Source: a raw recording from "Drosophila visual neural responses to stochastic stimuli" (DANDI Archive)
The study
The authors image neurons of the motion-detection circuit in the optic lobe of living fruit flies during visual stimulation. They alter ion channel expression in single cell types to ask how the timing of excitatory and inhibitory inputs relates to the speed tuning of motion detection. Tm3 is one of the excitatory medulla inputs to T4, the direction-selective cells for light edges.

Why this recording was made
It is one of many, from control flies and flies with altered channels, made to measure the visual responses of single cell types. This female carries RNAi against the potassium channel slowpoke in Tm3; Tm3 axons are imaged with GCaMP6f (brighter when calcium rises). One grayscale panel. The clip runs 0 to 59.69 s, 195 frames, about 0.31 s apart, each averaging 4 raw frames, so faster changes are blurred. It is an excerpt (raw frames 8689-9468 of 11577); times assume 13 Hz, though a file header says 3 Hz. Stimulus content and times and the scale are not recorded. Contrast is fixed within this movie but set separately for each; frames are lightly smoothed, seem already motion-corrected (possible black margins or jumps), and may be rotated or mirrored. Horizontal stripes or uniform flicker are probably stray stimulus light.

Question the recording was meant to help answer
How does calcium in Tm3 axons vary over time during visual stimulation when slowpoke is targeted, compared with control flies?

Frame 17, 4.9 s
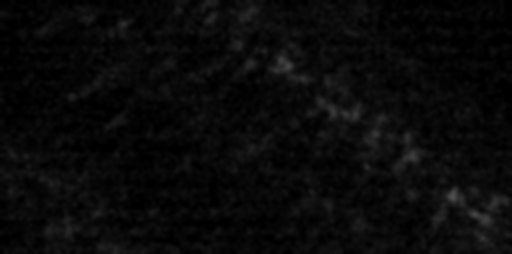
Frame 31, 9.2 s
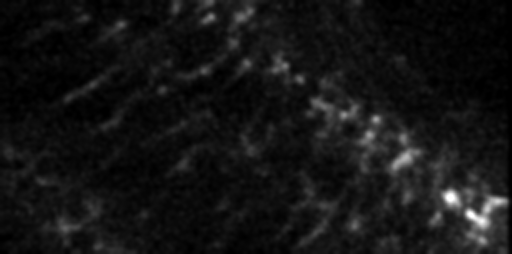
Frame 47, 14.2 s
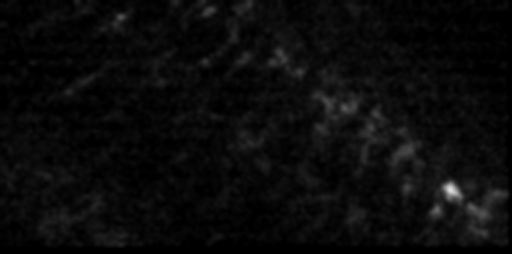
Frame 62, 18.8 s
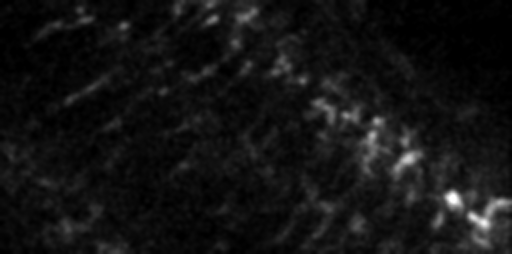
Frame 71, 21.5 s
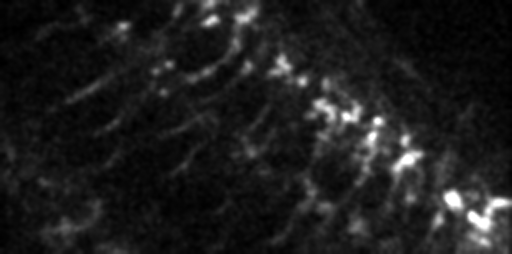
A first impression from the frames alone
One Tm3 swelling holds its calcium longer than its neighbours at every offset. After each high phase (3.4, 14.2, 23.4-23.7, 33.5-33.8, 44.0-44.3, 53.5-54.5 s) the round swelling still outshines the bent and elongated clusters, although the bent cluster matches or rivals it during several high phases. It then sinks close to its neighbours (4.9, 16.9, 25.5, 37.2, 56.0 s), so high GCaMP expression alone does not explain the excess. Repetition over six offsets suggests a stable local property: slower extrusion, a larger volume per membrane area, weaker repolarization, longer input, or a different labelled cell. BK loss could lengthen depolarization, but why only here would be the open question. Display saturation exaggerates the lag.

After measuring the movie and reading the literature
Two neighbouring Tm3 spots dim late
In one fly, two neighbouring spots among the Tm3 nerve endings keep their calcium signal slightly longer than nearby endings at five of six stops in activity, probably because their input ends a fraction of a second later; the cause was not tested.

What cannot be shown comes first. No control movie could be scored, none of five other movies shows a clear equivalent, and stimulus times and cell identity are missing. Nothing here links the finding to BK loss.

Within this fly the observation holds. Tm3 terminals alternate between about five seconds of activity and five of quiet. The round swelling goes from 1.2 times the bent cluster in activity to 2.1 times just after offset, and back to 1.2. Much of it clips, but a nearly unclipped ring round it and a never-clipped spot beside it behave alike. At five of six offsets each keeps more of its own pre-offset signal than all seven neighbours; at the fifth the ring beats six and the small spot only three. Neighbours that start equally high do not have long tails.

So the reader saw something real, but it is a pair of spots. Its rank among 52 regions is first and second for the whole clip, yet third and fifth in the second half. Other regions in the same movie have long tails too, so this is the end of a range rather than a class apart.

The suggested slow clearance is less secure. One fit gives a decay about 0.25 s longer, with intervals excluding zero; another, started a frame later and without the blurred offset, gives nearly equal decays. In 14 brief dips within active phases the small spot falls as quickly as its neighbours, although the ring falls less. A fixed slow clearance should slow both. History dependence at offset and a slightly better low-pass fit point the other way, weakly.

A simpler reading is that drive to this place ends a little later. Before most offsets the pair is still near its high level while neighbours have begun to decline. A simulation shows that an end up to 0.23 s later, with unchanged decay and the movie's four-frame averaging, is enough for the gap. Averaging alone would treat all terminals alike, so a real local difference remains, but its form is not resolved.

Whether the two spots belong to one cell is open: their shared residual is no stronger than that of other close pairs once population components are removed.

The nearest opened paper reports bouton-specific calcium dynamics in mouse axons. The source text was not accessible. What is left as new is one late-dimming pair in one fly, with a probably ordinary cause.

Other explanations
1. Slower calcium dynamics in one arbor, including its clearance (about 20%). For: decay excess, low-pass fit, hysteresis (small spot 0.88 times the population on the rise, 1.98 on the fall). Against: normal dips in the small spot; near-equal decay in one fit.
2. Slow clearance only in a large swelling (about 10%). For: the ring falls less in dips (0.79). Against: the small spot shares the post-offset lag.
3. Different labelled cell or uneven knockdown (about 8%). Not tested; both spots follow the population at r = 0.94.
4. Clipping, indicator nonlinearity or high expression (about 7%). Against: unclipped ring and small spot; hysteresis. The ring's lesser fall in dips could reflect a compressive response (its best power is 0.7).
5. Focus, motion or regional out-of-focus signal (about 5%). For: frame 45 is blurred; haze at (415,188) shares the residual (0.62-0.70). Against: the lag recurs under varied shifts, and neighbours stay sharp in frames 10, 12 and 77.
One cell for both spots is weakly supported: their residual correlation is 0.71 after regressing out eight terminals, but 0.51 after removing three population components, where 40 pairs at similar distance reach 0.53 at the 90th percentile and 0.61 at most.

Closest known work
PMC4948842 (opened, passages) is nearest: boutons of mouse cortical axons differ in presynaptic calcium dynamics according to mitochondria. Same: calcium differs between boutons. Different: cultured mouse neurons, known mitochondria and stimulation; it also notes a limited role of mitochondria at the Drosophila NMJ. Left as new: only one pair of late-dimming spots in one fly's Tm3 band, cause unknown.
PMC12672718 (opened, passages): model of fly optic-lobe temporal filtering, Tm3 transient as a cell type; the passages read give no differences between terminals.
PMC7655108 (opened, passages): channel localisation in fly motion neurons, mainly T4/T5; the passages read contain no Tm3 terminal kinetics.
PMC10616905 (not opened; openings): bouton differences in calcium plasticity in the fly mushroom body.

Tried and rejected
Rejected: clipping as sole cause (ring and small spot); bleed into the small spot (valley; local-background tail 0.29); static nonlinearity alone; starting level; a one-terminal effect.
Processing: four-frame averaging with a common end time acts on all terminals alike and cannot alone make one pair late, but it can turn a delay of up to 0.23 s into the observed tail, so delay and slow decay cannot be separated. Motion correction and frame 45 blur affect the second offset. The excerpt gives six offsets of a longer session, and the reader picked the spot after seeing them.
Not specific to the site: c345 and the upper-left spot also show positive hysteresis; regions at (322,137), (318,152) and (410,198) also have high tails.
Withdrawn from my first version: 'ranked first and second in both halves' and the shared residual as good evidence for one cell.
Not possible: control comparison, uniform flashes, unaveraged frames, z-stack.

